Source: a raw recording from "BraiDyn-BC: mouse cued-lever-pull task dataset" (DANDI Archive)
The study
Water-restricted, head-fixed mice learned over 15 sessions to pull a lever with the right forelimb within 1 s of a tone and hold it for a water drop, while the whole dorsal cortex was imaged through the intact skull.

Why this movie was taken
It is one of many recordings collected to link cortical activity with behaviour during learning; nobody chose it for what it shows. Male VG1-GC#78 (VGluT1-Cre::Ai162, 204 days), awake, day 6. GCaMP6s in excitatory neurons reports population calcium, not single cells. Olfactory bulbs top, visual cortex bottom, left hemisphere left. Left panel: blue-excited fluorescence, fixed contrast. Right: blue minus violet dF/F, brighter = more active, against each pixel's 25th percentile in this clip, -8.3% (black) to +35.5% (white); some blood-flow signal remains on vessels. Nine raw frames averaged per frame, about 0.3 s apart, 0 to 59.4 s of a longer session. No length scale. Tones: 3.8 s (successful pull), 57.5 s (missed); water 4.6 s. Main pulls: 4.5-7.9, 14.1-15.3, 20.3-22.4, 29.8-31.2, 32.9-35.1, 36.5-44.3, 46.2-53.1 s, plus shorter ones. Licks in bouts from 4.6 to 53.9 s. Load-sensor movement is highest at 24-26 s.

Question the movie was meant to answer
Does activity across the dorsal cortex change around tones, pulls, licks, water and body movement, and if so where and when?

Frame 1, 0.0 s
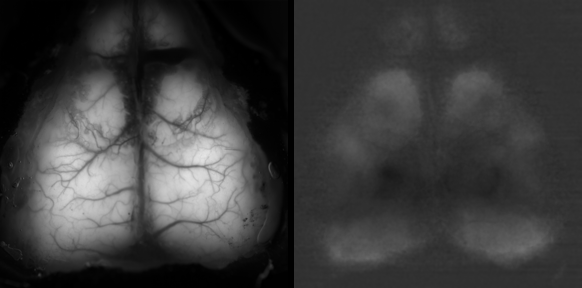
The excitatory neurons of the whole dorsal cortex are on view here, from the frontal motor areas (M2, M1) just behind the olfactory bulbs, through somatosensory cortex, to visual cortex at the back, with retrosplenial cortex along the midline. When these cells fire, calcium enters and GCaMP6s brightens, then decays over roughly a second, so each patch sums many cell bodies, dendrites and axons and lags their spiking. In other work, a tone-cued forelimb pull engages motor and forelimb somatosensory cortex, licking engages anterolateral motor and orofacial areas, and general movement or arousal raises activity widely. The recording tests which of these appear in a thirsty mouse on day 6 of learning.

Before any listed tone or main pull, the cortex is already unevenly active. Both frontal motor regions and both visual cortices sit modestly above their own low-activity reference, as does a weaker lateral patch lying in front of barrel cortex, probably mouth or forelimb cortex, clearer on the left. Medial parietal and posterior somatosensory territory lies at or below reference, deepest on the left. The near mirror symmetry fits callosally coupled spontaneous or arousal-related activity in an awake animal, rather than a one-limb command. Residual blood-volume signal could contribute to the dark patches.

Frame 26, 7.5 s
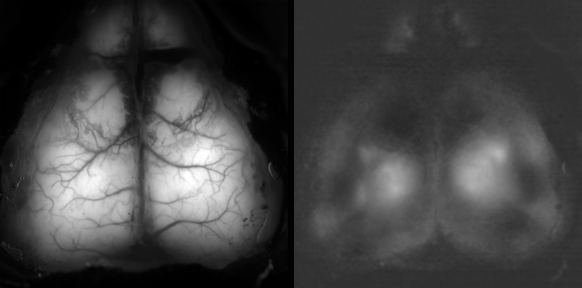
Around the rewarded trial, the excitatory network goes from a quiet state to broad activation, then to activity centred on somatosensory cortex. Before the tone the body is nearly still on the load sensor, and paired dips deepen in territory probably representing limbs and trunk. Retrosplenial and adjoining medial cortex rise briefly at 1.2-1.5 s, but by 3.6 s nearly the whole dorsal cortex is low, so this trough precedes the cue at 3.8 s.

The trough lifts to about reference by 4.5 s, after the tone and as the pull begins; similar recoveries occurred uncued at 2.1 s, so a tone response is possible but unproven. By 5.1 s, after tone, pull onset, water and first licks, both hemispheres have risen together, fitting arousal plus movement. Activity then concentrates in the same medial somatosensory areas that had dipped, while frontal motor cortex falls below reference by 6.3 s and partly recovers. Limb and trunk cortex sags from about 21% to 14% at 6.9-7.2 s, after licking stops at 6.4 s though the lever is still held, and regrows when licking resumes at 7.2 s. Grip alone therefore does not set its level; licking, posture and limb feedback probably add. The response is bilateral and at least as strong on the right, so it is not a simple left-hemisphere right-forelimb command. Tone, water and licking fall too close together to separate, and residual blood signal may deepen the frontal dip.

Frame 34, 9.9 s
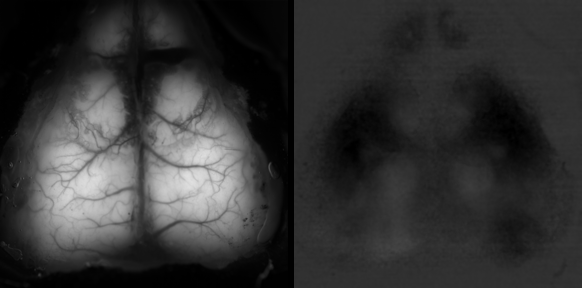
The somatosensory network switches off soon after both the lever pull and the licking end, which links its activity to movement without showing which movement drives it. Medial limb and trunk territory is still strengthening at 7.8 s, mainly on the right, where a small anterolateral focus, probably forelimb cortex, is brightest. The last licks of this bout end at about 7.8 s and release is at about 7.9 s. Both sides remain high at 8.4 s, then fall steeply to near reference by 9.6 s, as expected if orofacial, limb and postural activity ends and GCaMP6s calcium decays. The stronger right focus fits left-limb bracing, but that limb is not tracked here.

The shutdown is not uniform. Posterior visual cortex, especially left, stays raised at 9.0 s, while anterolateral motor and face or forelimb cortex drops far below reference by 9.9 s. Medial frontal cortex meanwhile returns close to reference, so the low zone has moved laterally. That undershoot probably reflects mainly reduced excitatory firing, because the fluorescence dips almost as far before blood-flow correction as after it.

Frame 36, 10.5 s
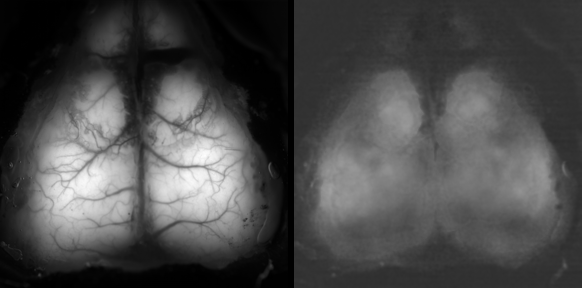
The excitatory network reignites from its trough within about 0.3 s, in two steps. By 10.2 s, frontal motor cortex (M2/M1) and barrel cortex, the lateral territory that answers whisker stimulation in this same animal, have risen together on both sides, while medial limb and parietal cortex lags. By 10.5 s, activity has filled in across medial somatosensory and parietal cortex and weakly reached posterior cortex; frontal motor cortex has nearly stopped climbing, and parts of visual cortex remain lower.

No tone or water falls here, so this wave needs no cue or reward, but a brief lever pull is logged at 10.3 s and a lick bout starts at 10.5 s. The frontal and barrel rise therefore begins with, or just before, a small self-initiated action, and the body territory joins as licking starts. In other mice, whisking activates barrel cortex mainly through thalamus and secondary somatosensory cortex rather than through whisker motor cortex (PMC10860602), so a whisk is a plausible companion. A general arousal shift could also recruit both areas.

Such a fast reversal is too quick for blood volume alone, which supports synchronously low firing during the preceding trough.

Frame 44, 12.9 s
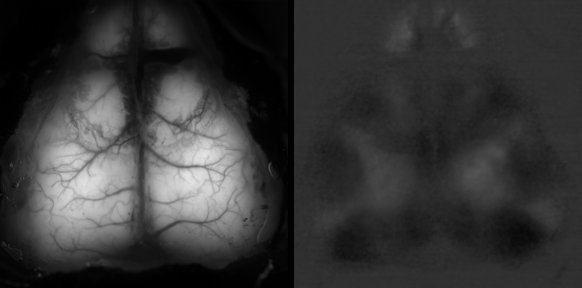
The excitatory wave breaks up by area and ends in a widespread decline. Frontal motor cortex fades first, between 10.8 and 11.4 s, while medial limb and trunk somatosensory cortex climbs and stays high on both sides until about 12.3 s. Barrel cortex falls to near reference by about 11.7 s although its surround stays active, so whisker territory drops out while body territory persists. Synaptic inhibition or loss of whisker input could do this.

The olfactory bulbs rise around 11.4 s and peak by about 12.0 s, after the cortical wave began. Mitral and tufted cells are glutamatergic, so a sniffing bout is plausible, but breathing is not tracked here.

Visual cortex collapses after 12.0 s, and by 12.9 s only weak medial somatosensory activity remains. A lick bout at 10.5-11.5 s and a short pull at 11.2-11.7 s run through this wave, and body cortex subsides within about 1 s of their end, so it follows a small action rather than a long pull. Licking, limb use and posture cannot be separated.

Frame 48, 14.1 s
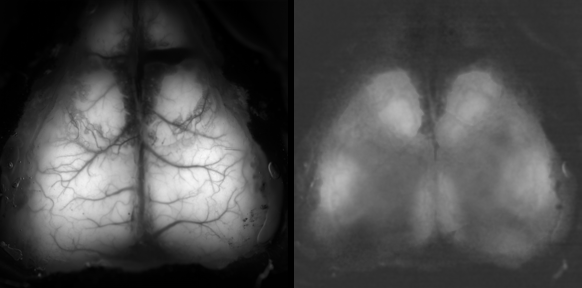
The excitatory network drops into another deep trough, lowest in frontal and lateral cortex, then reignites just as an uncued pull and a lick bout begin together at 14.1 s. Medial limb and trunk somatosensory activity fades by 13.2 s and the olfactory bulbs fall below reference, while anterolateral motor and face or forelimb cortex sinks furthest at 13.5 s, especially on the right.

By 13.8 s, medial frontal motor cortex (M2/M1) and barrel cortex have risen on both sides. By 14.1 s the wave covers most of the cortex and includes paired retrosplenial bands, while medial limb somatosensory cortex and left posterior visual cortex lag.

The frontal rise slightly precedes the detected pull and licks, so feedback from them is unlikely to be the trigger. The stronger left frontal focus suits preparation of a right-forelimb movement. The 10.2 s wave began in the same frontal and lateral pair around a brief pull and licking, so a shared step toward acting is likely, with whisking or an arousal shift as alternatives.

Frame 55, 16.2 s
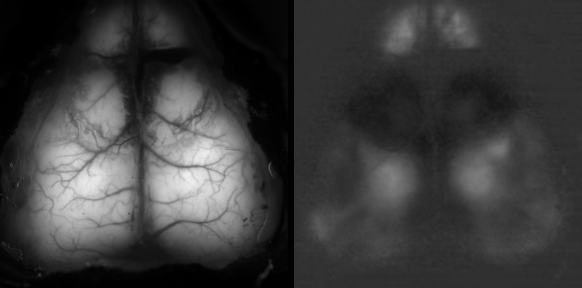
The uncued pull, with its lick bout and vigorous body movement on the load sensor, runs through the same sequence as the wave at 10.2 s: activity begins in frontal and barrel cortex, spreads everywhere, then contracts onto body somatosensory cortex. By 14.4 s medial limb and trunk areas have joined in, and retrosplenial activity merges into the wave. Frontal motor cortex (M2/M1) fades by 15.0 s, mid-pull, so it is active around initiation rather than throughout the movement. Limb and trunk cortex instead builds to its strongest around 15.3-15.6 s, as licking (to 15.0 s) and the pull (to 15.3 s) end, and has more than halved by 16.2 s, as expected for movement-related and sensory activity smoothed by GCaMP6s. Its small anterolateral focus, probably forelimb, is again stronger on the right, which weakens my reading of the left frontal lead as a right-limb command.

Barrel cortex drops out again, deepest on the right, while the olfactory bulbs rise from 14.4 s and stay high, so sniffing may be part of this sequence. The frontal undershoot, 1.5-2 s after frontal activation, probably reflects reduced firing, since blood-flow correction changes it little.

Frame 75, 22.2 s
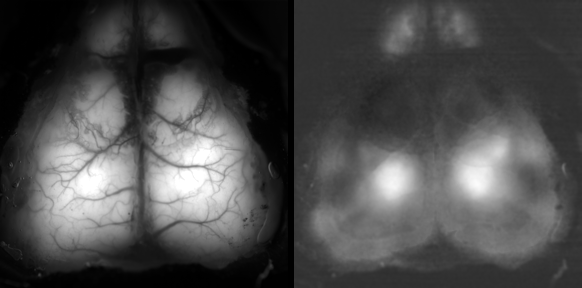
The excitatory network runs through two more activation waves, each accompanied by licking and pulling. After the 17.1 s trough, frontal motor cortex (M2/M1) and barrel cortex burst together on both sides at 17.7 s, about 15% above reference, while limb and trunk cortex is still near reference. A short pull (18.2-19.0 s) and licks (18.3-19.0 s) follow about 0.5 s later, so the burst leads the detected action. Body cortex then climbs as frontal cortex fades: by 19.2 s frontal cortex is back near or below reference while limb, trunk and visual cortex and the olfactory bulbs are high. A long pull is thus not required.

Activity has fallen again by 20.1 s. The next wave looks different: as the pull starts at 20.3 s only anterolateral motor strips are weakly raised, then paired retrosplenial bands light up at 20.7-21.0 s, as licking resumes at 20.9 s. Paired lateral foci follow at 21.3 s, probably face or mouth cortex, stronger on the right. At 22.2 s, just before release, limb and trunk cortex reaches its highest level of this interval, so its peak need not follow release. Right forelimb cortex exceeds the left, again arguing against a simple right-limb command. Body-cortex peaks now recur about every 3-4 s, in step with repeated bouts of licking and body movement.

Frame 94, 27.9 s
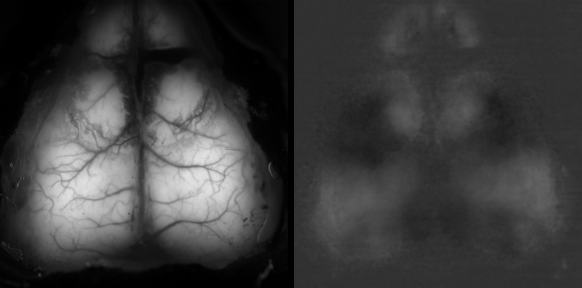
Limb and trunk somatosensory cortex stays active well beyond the pull's end at 22.4 s, then rises again with vigorous body movement. It is only partly lower at 23.7-24.0 s, too long after release for GCaMP6s decay alone, and the load sensor stays high through 22-24 s. By 25.2 s, inside the 24-26 s load-sensor peak and at the end of a lick bout (24.1-25.4 s) with only short pulls, both hemispheres are broadly active and frontal motor cortex is modestly raised. The body areas remain intense at 26.1 s, then fall steeply once movement subsides. This ties the pattern to whole-body movement and licking, with postural feedback and arousal as probable drivers. The right forelimb focus leads until 25.2 s; the sides are more even by 26.1 s.

Barrel cortex is again relatively spared, and at 27.0 s is close to reference on the right while visual cortex stays raised. At 27.3-27.6 s the contrast reverses in a brief burst: medial frontal motor cortex and barrel cortex rise to 10-17% on both sides while limb cortex keeps falling. By 27.9 s the burst is fading and anterolateral cortex is deeply low. No lick or pull accompanies it, and no new body wave has followed.

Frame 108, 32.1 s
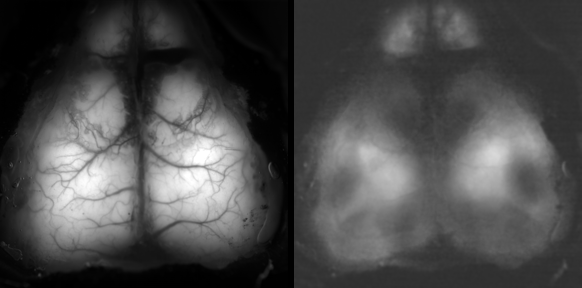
The excitatory network runs its clearest frontal-first wave yet, around an uncued pull (29.8-31.2 s) that starts together with licking (29.8-31.7 s). By 28.5 s the medial frontal patches have dimmed and anterolateral cortex is low. At 28.8 s frontal motor cortex (M2/M1) rises again, joined briefly by barrel cortex, more on the right. By 29.4 s the barrel signal has gone and anterior motor cortex alone is raised on both sides while limb somatosensory cortex sits below reference. GCaMP6s lags spiking, so frontal firing leads the detected pull and licks by about 1 s and cannot be feedback from them. This fits preparation of movement, though small unlogged movements or arousal remain possible, and the frontal rise has no clear left bias.

By 30.0 s nearly the whole cortex is active. Frontal cortex fades by 30.6 s, mid-pull, while limb and trunk cortex keeps strengthening to about 32.1 s, 0.4 s after the last licks and a short pull end. Forelimb foci appear on both sides, at first stronger on the right and nearly even by 32.1 s; licking, limb use and bracing could all contribute. Barrel cortex drops out again relative to its surround, and the olfactory bulbs rise late, consistent with sniffing.

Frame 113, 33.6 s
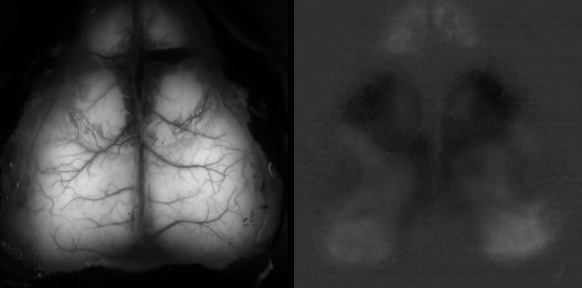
The excitatory network fires a brief frontal and lateral wave at the next pull, but this time body somatosensory cortex does not follow. Limb and trunk cortex, with its right forelimb focus, is already fading at 32.7 s. By 33.0 s, just after pull onset at 32.9 s, frontal motor cortex (M2/M1) has risen on both sides and the barrel dropouts have filled in, while medial limb cortex keeps declining. The frontal rise brackets onset, so command and early feedback cannot be separated.

The wave then collapses: by 33.6 s frontal and anterolateral motor cortex lies far below reference and limb cortex is back near reference, though the pull continues to 35.1 s. No licks are recorded after 31.7 s in this interval, unlike the pulls at 14.1 and 29.8 s. This argues that holding the lever does not by itself sustain body-cortex activity; licking, body movement or posture adjustment probably matters more. Abruptly reduced firing probably drives the fall, with residual blood signal adding little. Visual cortex stays raised longest, especially on the right, while the olfactory bulbs fade.

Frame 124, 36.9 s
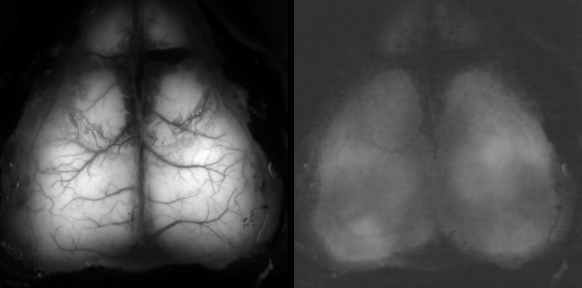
The excitatory network splits into a frontal-whisker system and a body system that can run separately. By 34.2 s medial frontal motor cortex (M2/M1) and barrel cortex have rebounded on both sides, peaking near 20% at 34.5 s, while limb and trunk cortex stays near or below reference. By 34.8 s that pairing persists around dark limb and anterolateral areas. No licks are recorded and the load sensor is almost silent over 34-36 s, so the body really is still; whisking is a good guess for what remains. The pull lasts until 35.1 s, so holding the lever clearly does not require raised body-cortex activity.

By 35.4 s, just after release, barrel cortex has faded and activity has shifted into anterolateral motor and face or forelimb cortex. The lick sensor is silent, so a forelimb adjustment, a mouth movement without contact, or preparation is more likely than licking itself. Frontal cortex stays raised to 36.3 s while limb cortex remains low, so frontal activity does not automatically spread backward, as my wave description implied.

Only when pulling and licking both start at 36.5 s does body cortex ignite: by 36.9 s both hemispheres are active, strongest at the right forelimb focus and left visual cortex, fitting movement and its feedback plus arousal.

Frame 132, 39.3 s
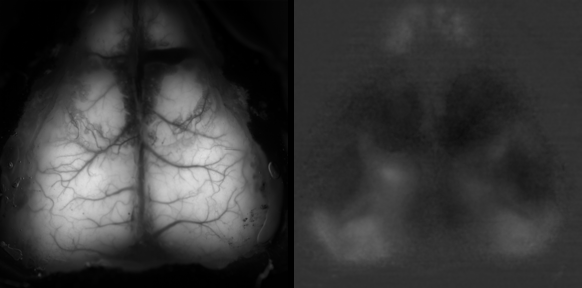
The excitatory network contracts from broad activation onto limb somatosensory cortex, then shuts down while the lever is still pulled. Medial frontal motor cortex fades from 37.2 s as limb cortex strengthens on both sides. The right forelimb focus peaks at about 38.1 s, whereas on the left a more medial and posterior focus, probably hindlimb, peaks at 38.4 s. Since each hemisphere mainly senses the opposite side, this could reflect left-forelimb and right-hindlimb bracing, a diagonal postural pairing, though those limbs are not tracked here.

Barrel cortex again lags well behind its surround on both sides, and the olfactory bulbs are strongly active by 37.8 s, repeating the suggested sniffing sequence.

By 39.0 s limb activity has collapsed and medial frontal cortex is below reference; by 39.3 s the low zone includes anterolateral cortex. Reduced firing probably explains most of it. Licking stopped at 37.6 s and body movement eases, while the pull lasts to 44.3 s, so body cortex again follows a bout of licking and movement, not the hold. The left hindlimb focus persists weakly, and visual cortex stays raised, with the right side recovering slightly.

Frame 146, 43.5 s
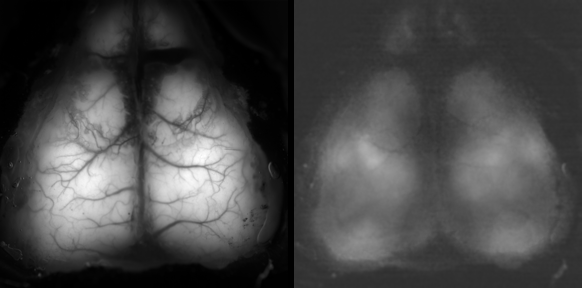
The excitatory network first runs its frontal-whisker mode without body cortex, then spreads backward, all within the pull that lasts until 44.3 s. From the 39.9 s trough, retrosplenial cortex rises briefly at 40.2 s, then frontal motor cortex (M2/M1) rises on both sides by 40.8 s and strengthens at 41.4 s, joined by barrel cortex, more on the right. Limb cortex meanwhile sinks below reference, and the load sensor is nearly silent over 40-42 s, so this repeats the 34 s split and fits whisking or motor preparation with a still body. Suppressed firing probably makes the dip, with some residual blood signal.

The lateral patches fade by 42.0 s. From 42.3 s frontal activity rebuilds and extends through forelimb and face territory toward barrel cortex, while hindlimb and most posterior cortex stays quiet. Licking resumes at 43.1 s, and by 43.5 s limb, trunk and visual cortex have ignited, frontal cortex is fading and the olfactory bulbs have begun to rise. The frontal and orofacial spread thus leads the licks by nearly 1 s, and the body wave accompanies them.

The forelimb focus is now brighter on the left from 42.3 to 43.5 s, opposite the pulling limb. Right-forelimb activity before release is plausible, and the right-sided bias I stressed is not fixed.

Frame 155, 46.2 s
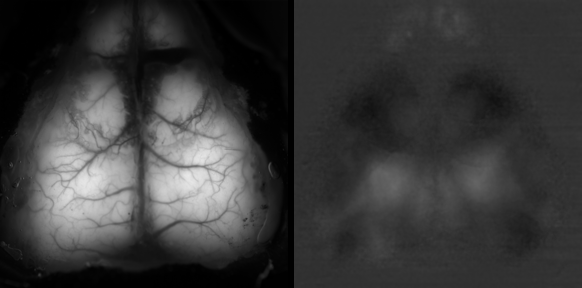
The excitatory network hands activity from frontal cortex to limb somatosensory cortex, which peaks between pulls and then collapses. Frontal motor cortex (M2/M1) fades by 43.8 s and keeps sinking to a deep trough at 45.6 s. On the left, the forelimb focus gives way by 44.4 s to a more medial and posterior one, probably hindlimb; on the right, both territories strengthen together. Both sides peak around 45.0-45.3 s, stronger on the right, 0.7-1 s after licking and the pull end together at 44.3 s. A very short pull at 45.1 s and strong load-sensor movement over 44-46 s show the mouse was still moving, so postural adjustment is a likely source; calcium lag alone would not explain continued growth.

Barrel cortex again falls behind its surround. The olfactory bulbs peak at about 44.1 s and have lost roughly half that rise by 45.0 s, so here they lead the body-cortex peak instead of following it. By 46.2 s limb activity is only weakly raised and lateral visual cortex is below reference.

The next pull starts at 46.2 s with anterolateral motor cortex still low and only slight medial frontal recovery, so a strong frontal rise does not precede every detected pull, weakening my preparation reading.

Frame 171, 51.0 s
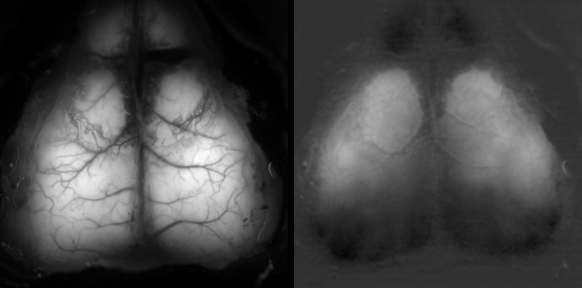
The excitatory network runs a brief frontal-whisker burst, then a slower anterior-to-posterior wave, all within the pull that lasts to 53.1 s and with no licks and little body movement recorded. By 47.1 s, 0.9 s after pull onset, paired frontal motor foci (M2/M1), barrel cortex and retrosplenial bands are strongly active while limb cortex is low. This resembles the 34 s split, but it follows onset, so whisking or a state shift fits better than initiating the pull.

The burst has collapsed by 47.7 s, leaving anterolateral cortex below reference. At 48.3 s a midline event follows: retrosplenial cortex flashes to about 15% with medial frontal cortex, without barrel cortex, and is fading by 48.6 s. By 49.5 s frontal cortex is modestly raised while visual cortex sinks deeply. Activity then strengthens through anterolateral motor and face or forelimb cortex by 50.1 s and reaches barrel territory by 51.0 s, still sparing visual and much of medial hindlimb cortex. The lick sensor is silent, so this front is not contact licking; preparation for a lick, for which anterior lateral motor cortex is needed in other tasks (PMC10620095), or mouth and whisker movement could recruit it. Visual cortex is probably firing less, with some blood signal; its usual late persistence is therefore not fixed. The olfactory bulbs are also below reference.

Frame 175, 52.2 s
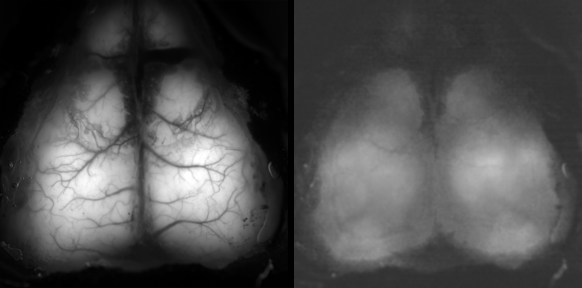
The excitatory network completes its front-to-back handover during the ongoing pull, passing through barrel cortex before igniting limb and visual cortex. Frontal and anterolateral motor activity weakens by 51.3 s, and by 51.6 s compact, paired lateral foci in barrel cortex stand out while the surrounding cortex is only modestly active. That symmetry fits a bilateral whisk or whisker contact, though whiskers are not tracked here.

Visual cortex climbs from below reference at 51.0 s to clearly active by 51.9 s, too fast for blood volume alone, so an arousal shift probably lifted its firing from a suppressed state. Licking resumes at 52.0 s, and by 52.2 s limb and trunk cortex has strengthened on both sides, brightest at the right forelimb focus, and the barrel foci have blended into it. The anterolateral front therefore began about 2 s before the licks, while the body rise comes with them. It also precedes release at 53.1 s by about 0.9 s, so release feedback cannot cause it; licking, with bracing or a posture shift, could. The olfactory bulbs have so far recovered only to about reference.

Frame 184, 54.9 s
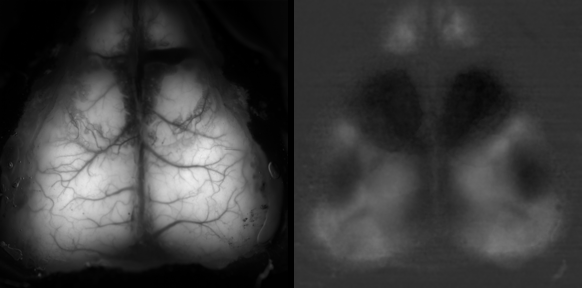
The excitatory network contracts onto limb and trunk somatosensory cortex, then winds down after the lever is released at 53.1 s. Frontal motor cortex (M2/M1) is near reference by 52.8 s, while limb cortex stays strong on both sides. The right forelimb focus is brightest over 52.5-53.4 s, joined by more medial and posterior body territory by 53.1-53.4 s. Release brings no abrupt change: limb cortex stays high to about 54.0 s, through continued licking and a last short pull that both end at 53.9 s, and then fades. Its decay thus follows the end of licking and limb use, not the release of the long hold.

Frontal cortex sinks far below reference by 54.6 s, and barrel cortex then falls to or below reference. Both were active early in this wave, so the dips probably reflect reduced firing after activity, perhaps by inhibition; blood-flow correction accounts for little of them. Between them a thin right forelimb-to-face strip and a small left lateral focus, probably mouth or face, linger; the last licks, to 53.9 s, may contribute.

The olfactory bulbs rise strongly by 53.1 s, again lagging the cortical wave.

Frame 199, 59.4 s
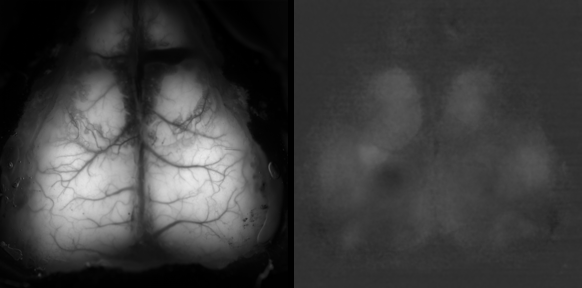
The excitatory network makes one more frontal-whisker burst, then meets the missed tone at 57.5 s without a broad activation wave. Limb and trunk cortex has faded by 55.8 s, lingering mainly on the right. By 56.1-56.4 s frontal motor (M2/M1), barrel and weaker retrosplenial activity have risen on both sides while visual cortex sinks. This burst follows the last lick and accompanies no pull, which favours whisking or a state shift. By 57.0 s it has collapsed into a widespread trough that leaves only weak anterior frontal activity.

Retrosplenial cortex is already recovering at 57.3 s, at the latest just before the tone can act, and medial frontal and retrosplenial cortex stay raised at 57.6-58.2 s while lateral cortex is deeply low. The tone may add to this, but it did not start it, and similar midline flashes occurred uncued at 1.2, 40.2 and 48.3 s. By 59.4 s frontal, barrel and a small left forelimb focus are modestly active as a brief pull is logged, too late to count, and body cortex has not ignited; there are no licks and the load sensor is nearly silent. Comparing just two trials, this suggests that movement, licking, reward and arousal, rather than the tone alone, drove the 5.1 s activation; low engagement could also explain the miss.

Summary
The excitatory neurons of the dorsal cortex acted as a linked, largely bilateral network that moved between two partly separable modes. In the frontal-whisker mode, frontal motor cortex (M2/M1) and barrel cortex rose together, often with retrosplenial bands (14.1, 17.7, 34.5, 47.1, 56.4 s). In the body mode, limb and trunk somatosensory cortex was high while frontal cortex faded, barrel cortex lagged far behind its surround and the olfactory bulbs often rose (15.6, 32.1, 38.1, 45.0 s). The handover depended on what the mouse did next. Frontal-barrel bursts followed within about 1 s by licking (10.2, 13.8, 17.7, 28.8 s) led to body waves of 15% or more; bursts without licking (34.5, 41.4, 47.1, 56.4 s) left limb cortex within about 5% of reference. Body mode tracked load-sensor movement (r = 0.80 over 2-s bins), and did so in the same mouse's resting recording without licks or rewards (r = 0.86), so neither is required. Most troughs were nearly as deep before blood-flow correction and probably reflect reduced firing. Whisking, sniffing, bracing and arousal are likely drivers, but I inferred them.

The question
Largely answered for movement and licking, not for tone or water. Every body wave accompanied a lick bout, usually with pulling, and limb cortex peaked within about 0.7 s of its end or during it. It was strongest during vigorous movement (25.2-26.1 s). Lever holding alone did not raise it: limb cortex averaged 16% when pulling and licking together but 5% when pulling without licks. Frontal cortex rises before some pulls and licks (13.8, 17.7 and 28.8 s), but not strongly before the 46.2 s pull, and its level did not follow load-sensor movement (r about 0). The rewarded trial activates both hemispheres by 5.1 s, yet tone, pull, water and licks overlap there. Around the missed tone a midline rise began before the tone could act, and no broad wave followed. With one success and one miss, tone and water effects cannot be separated, and learning cannot be judged.

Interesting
1. Barrel cortex activates early, then stays near or modestly above reference while surrounding body cortex is at 15-35% (14.1 versus 15.6 s). The area's identity is supported by right-whisker stimulation in this animal, which lights the matching left territory. Whisking may stop, or inhibition may suppress this area; the cause is unknown. Film the whiskers and image interneurons.

2. The olfactory bulbs usually rise late, about 1 s after licking starts and 0.3 s after body cortex, though at 44.1 s they peaked before it. Sniffing could be coupled to movement or licking bouts, or feedback from cortex could excite mitral and tufted cells. I am fairly sure of the timing and unsure of the cause. Record breathing, then block nasal airflow or silence the feedback.

3. Forelimb foci are stronger on the right during body mode, ipsilateral to the pulling limb, by about 7 percentage points, but the left leads at 42.3-43.5 s. The bias is only about 2 points in the same mouse at rest, so uneven optics alone is unlikely. Left-limb bracing might explain it; confidence is moderate for the bias and low for the cause. Track all four paws, measure support forces and switch the pulling limb.

